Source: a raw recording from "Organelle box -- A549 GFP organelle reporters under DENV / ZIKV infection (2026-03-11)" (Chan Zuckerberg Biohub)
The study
Live A549 human lung adenocarcinoma cells, each well carrying one GFP-tagged organelle marker, were imaged in 3D every 6 h on a spinning-disk confocal: two uninfected wells, one with dengue virus and one with Zika virus per marker.

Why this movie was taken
It is one of 18 uninfected control fields for this marker (wells A1, B1; this one is B1), for comparison with 9 dengue and 9 Zika fields. It was not chosen for what it shows and may be uneventful. Left: GFP-tagged MAP1LC3B, a marker for autophagosomes, as a maximum projection that may not span the cells' whole depth; gamma 0.7, fixed contrast, brightest parts can saturate. Right: the same field in label-free phase reconstructed from brightfield, one plane. No nuclear, membrane or infection channel is shown. 0.353 µm per pixel. Only 4 frames, at 0, 6, 12 and 18 h after the first, so cells can move, divide or detach unseen between frames. No correction for bleaching, drift or focus. Fields of one well may overlap.

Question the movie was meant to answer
Without virus, how do the distribution and brightness of the MAP1LC3B signal, and the cells' shape, number and position, compare across 18 h?

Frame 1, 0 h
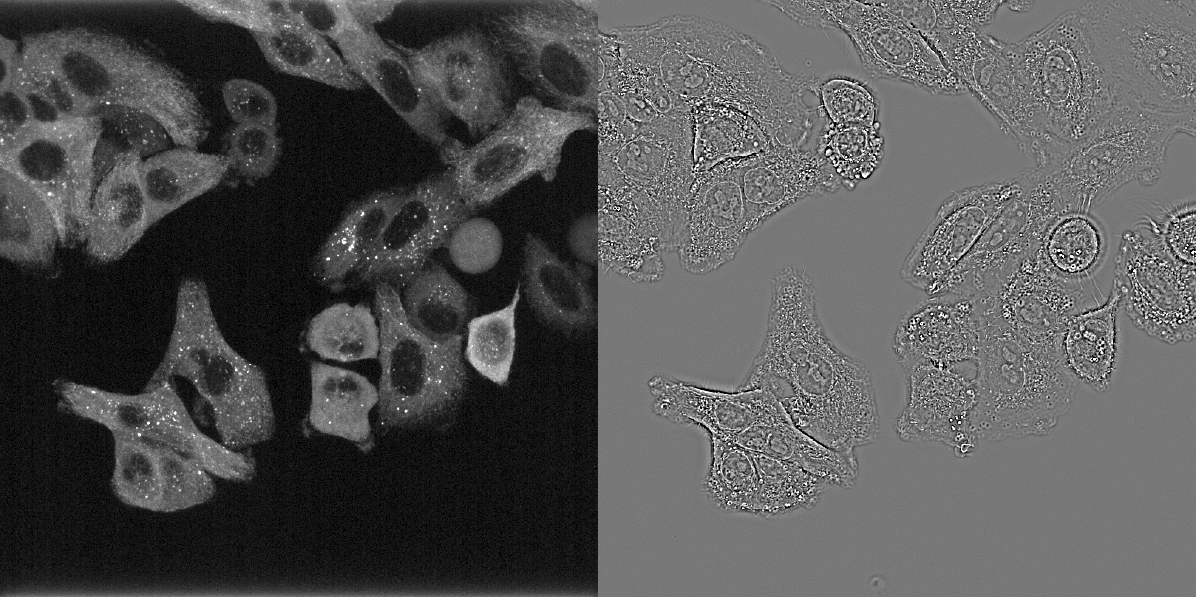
These A549 cells carry GFP-tagged LC3B, which reports autophagy, the route by which a cell wraps cytoplasm in membrane and delivers it to lysosomes. From other work, soluble LC3B is conjugated to phosphatidylethanolamine on growing autophagosomes, turning diffuse signal into puncta; lysosomal acid then quenches GFP and proteases degrade the inner pool. Puncta therefore reflect formation balanced against clearance, not flux. Dengue and Zika viruses both remodel this pathway, so this uninfected field measures how much LC3B and the cells vary without virus over 18 h.

At the start, most LC3B is diffuse in the cytoplasm with scattered puncta, which fits basal autophagy. Nuclei are weaker, whereas overexpressed EGFP-LC3 was enriched in COS-7 and HeLa nuclei (PMC2843706). Cells differ widely: some have few puncta, while one in the central group holds a dense cluster of large, bright ones, probably accumulated autophagosomes, although LC3B on damaged lysosomes or in aggregates would look similar.

The cells form loose, spread islands with open substrate to move into. One is spherical with thin fibres anchoring it and even LC3B with no nuclear shadow, probably in mitosis; a second sphere lies partly out of view. Two brighter neighbours with small, lobed nuclei face each other across a narrow gap and may be recent daughters. Another touching pair at the edge of the upper-left island is still rounded, one member covered in blebs, but has clear nuclei and LC3B puncta; it may also have just divided or be loosely attached. A small, angular cell is brightest, perhaps because it is thicker or expresses more reporter.

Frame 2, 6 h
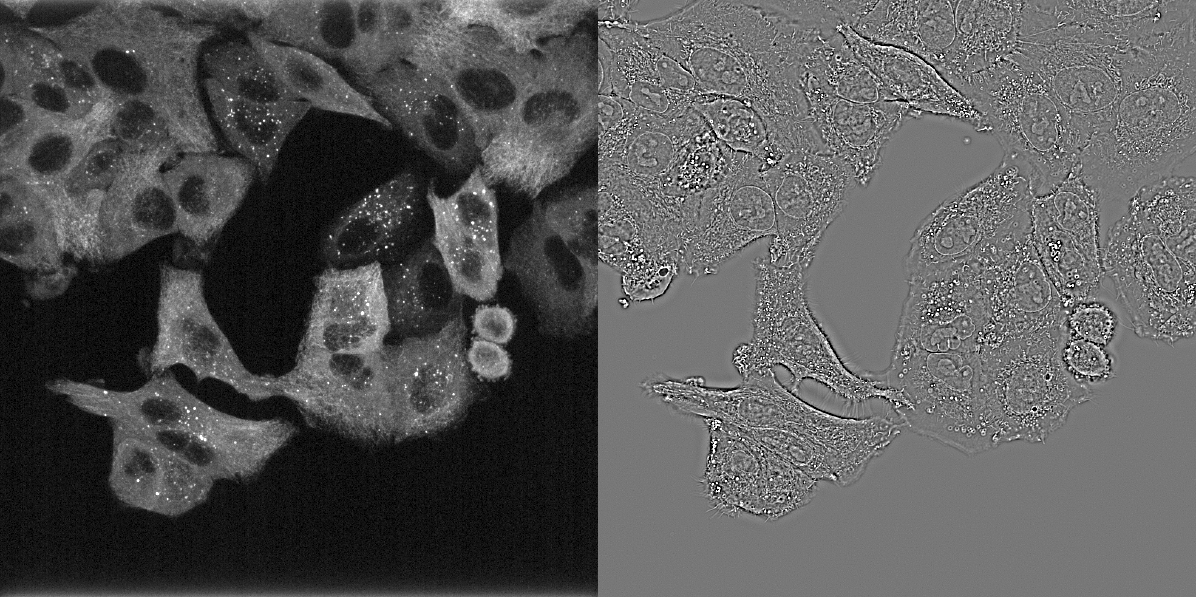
The islands are knitting together as cells spread and move over open substrate, and cell-covered area rises from about 50 to 59% of the field. The tall cell of the lower group now bridges on two sides: its broad end abuts the upper sheet and a thin process reaches the central group. The rounded, blebbing pair has become two flat, dim, neighbouring cells at the sheet's edge, so those cells were viable and spreading. The two bright neighbours have also flattened and closed their gap, with larger nuclei lying close together. This supports their being recent daughters re-spreading after division, and they now show more bright LC3B puncta, although flattening alone makes puncta easier to see.

The spherical cell and the small angular cell are no longer recognizable. Nearby are two small, round, bright cells side by side, probably just divided, and a bright spread body with two nuclei and large puncta. These could be their progeny, but the 6 h gap hides lineage.

The dense LC3B cluster is gone. A dim cell near its site holds many scattered bright puncta, so the cluster may have dispersed or cleared, or its cell moved. Elsewhere puncta remain variable, without a uniform rise, consistent with continuing basal autophagy. Some cytoplasm looks fibrous, perhaps from LC3B's known association with microtubules (PMC2843706).

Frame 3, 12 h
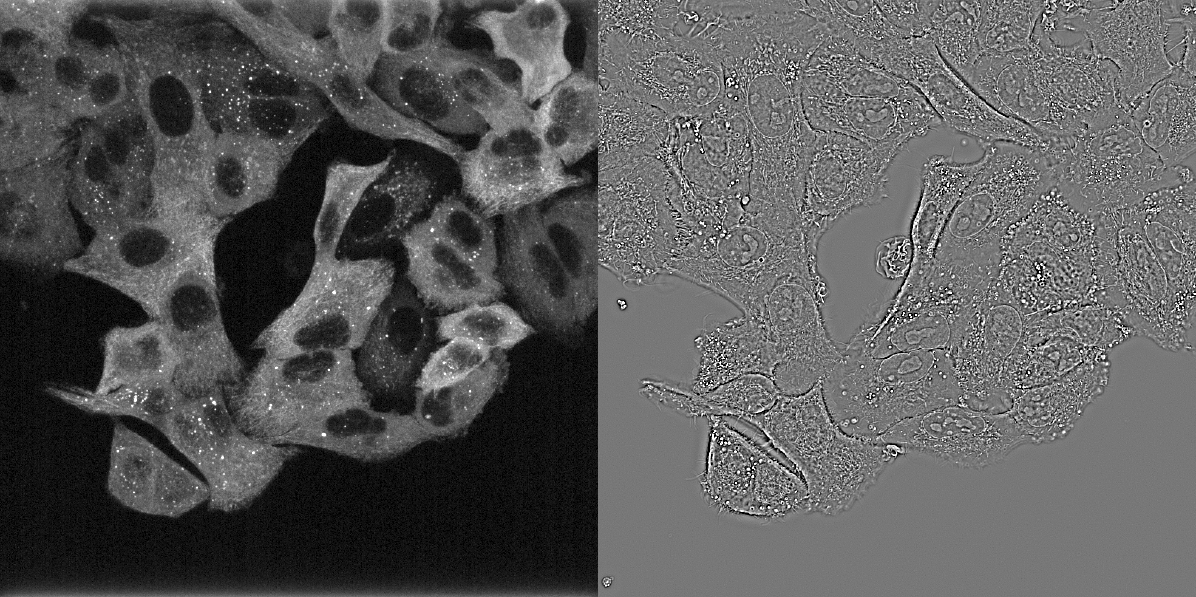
The islands are merging into one sheet as cells spread into the remaining space. Two broad cells with large nuclei now form a wide bridge from the upper sheet to the lower group, where a narrower cell stood before; whether it widened or others moved in is unclear. A slender, LC3B-bright cell with a compressed nucleus now stretches along the far side of the gap, where none stood at 6 h, so the gap is being occupied from both sides and has shrunk from about 3,500 to 2,100 square micrometres. The lower group is also remodelling, with a cleft separating its lowest part.

Where the two small round cells sat, two bright, flattened cells lie side by side, supporting a recent division followed by re-spreading. The earlier daughter pair still faces across a straight border. The bright body with two nuclei has spread without an evident internal border, so it may be one binucleate cell, though two overlapping cells would look similar.

LC3B puncta shift cell by cell: those in the dim central cell look finer and fainter, while a slender lower cell holds a bright cluster. This fits unsynchronized basal autophagy. A round body in the gap has almost no LC3B signal, perhaps a dying cell that lost its cytosol.

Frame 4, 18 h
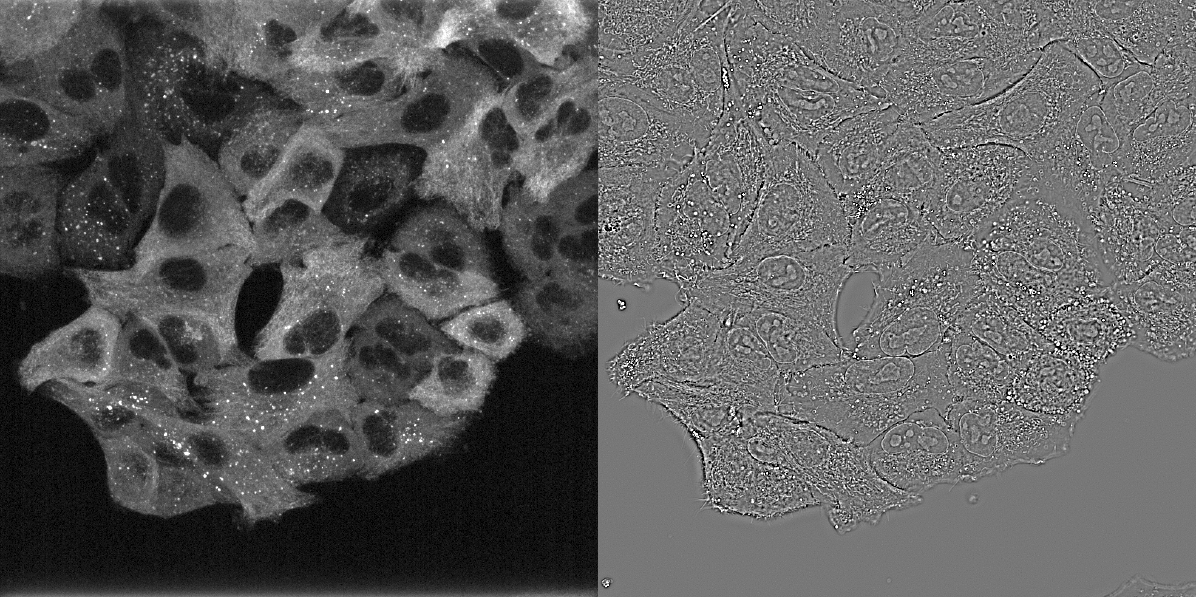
The islands have nearly become one continuous sheet: cells have moved and spread into the central gap, leaving a lens-shaped hole of about 280 square micrometres, down from 2,100. The lower cleft has closed too. The outer lower edge also advanced, by roughly 10 to 20 micrometres where the lower and central groups join, while its lowest part stayed put. In other epithelia, crawling protrusions and contractile actin close such holes (PMC4510701); neither is labelled here. The nearly LC3B-free round body is gone, perhaps detached or engulfed.

Where the bridge's lower cell had one nucleus, two smaller cells now lie side by side across a thin border, one with an LC3B-rich patch against its nucleus. They are probably daughters, though a neighbour could have moved in. Beside the former round pair, a dim cell that had one nucleus is likewise replaced by two dim cells with a border between their nuclei, probably another division. The body with two nuclei now shows a sharp, roughly twofold step in LC3B between a dim part and a bright part, each with its own nucleus, which favours two closely apposed cells over one binucleate cell.

LC3B remains mostly cytoplasmic, with puncta abundant in the lower group and sparse in the broad bridge cells. Overall puncta density is almost unchanged while cells have crowded together, so an infection effect must exceed cell-to-cell variability.

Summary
Autophagy packages cytoplasm into membranes for lysosomal breakdown, and GFP-LC3B puncta mark the balance between autophagosome formation and clearance. In these uninfected A549 cells most LC3B stayed cytoplasmic and weaker in nuclei, with puncta that differed between neighbours and times, as expected of unsynchronized basal autophagy. At 0 h the cells formed loose islands, with one probable mitotic sphere, two probable recent daughters, a second rounded pair and one cell holding a dense cluster of puncta. By 6 h both pairs had flattened, two small round cells suggested another division, and the cluster was no longer recognizable. At 12 h broad cells bridged the upper and lower islands, a slender bright cell lined the gap, two flattened cells lay where the small round ones had been, and a nearly LC3B-free round body sat in the gap. By 18 h spreading, movement and probable further divisions had made a nearly continuous sheet around a small hole, and that body was gone.

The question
Partly answered. All four frames show LC3B mainly cytoplasmic with variable puncta. Bright puncta numbered about 15, 16, 17 and 16 per 1,000 square micrometres of cell area at 0, 6, 12 and 18 h, and mean cell brightness rose only about 14%, too little to separate from cells entering the view, focus or thickness. Three other uninfected fields spanned about 11 to 21 puncta per 1,000 square micrometres, so field differences exceed any trend here. Cell shape and position changed more: cover rose from about 50 to 75% of the field, and visible nuclei or rounded cells from roughly 34 to 47 by a rough hand count. Division and entry from outside cannot be separated. Six-hour gaps prevent reliable tracking, bleaching and focus are uncorrected, and the projection may miss depth. LC3B puncta alone cannot give flux, and a few fields from two wells cannot define the control range.

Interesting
First, LC3B puncta may fall during division and return afterwards. The 0 h sphere has even signal without puncta, and bright puncta become about three times denser in the probable daughters by 6 h. Yet a count scaled to each cell's own haze shows no such rise, and the other rounded pair already has puncta, so rounding and flattening could explain it. Other work shows that autophagosome initiation is repressed in mitosis and advises against LC3 as its readout (PMC7138195). Confidence is low; minutes-scale imaging with a DNA marker and ATG13 or WIPI2 puncta would test it.

Second, a bright body with two nuclei lies near the former sphere's site at 6 and 12 h with no clear internal border, but at 18 h a twofold LC3B step separates its two halves. This favours two closely apposed cells, possibly daughters or overlapping neighbours, over a binucleate cell. Confidence is moderate that two cells are present at 18 h and low about their origin. A membrane marker, a DNA marker and continuous tracking would decide.

Third, cells filled inner and outer space together. From 12 to 18 h the central gap and the open ground outside each lost about 1,800 square micrometres, while the lowest part of the edge stayed fixed. General spreading and added cells could therefore close the gap without a special closing mechanism. Confidence is high for the areas in this field and low for the cause. Tracking many fields and inhibiting Rac or myosin would test it.

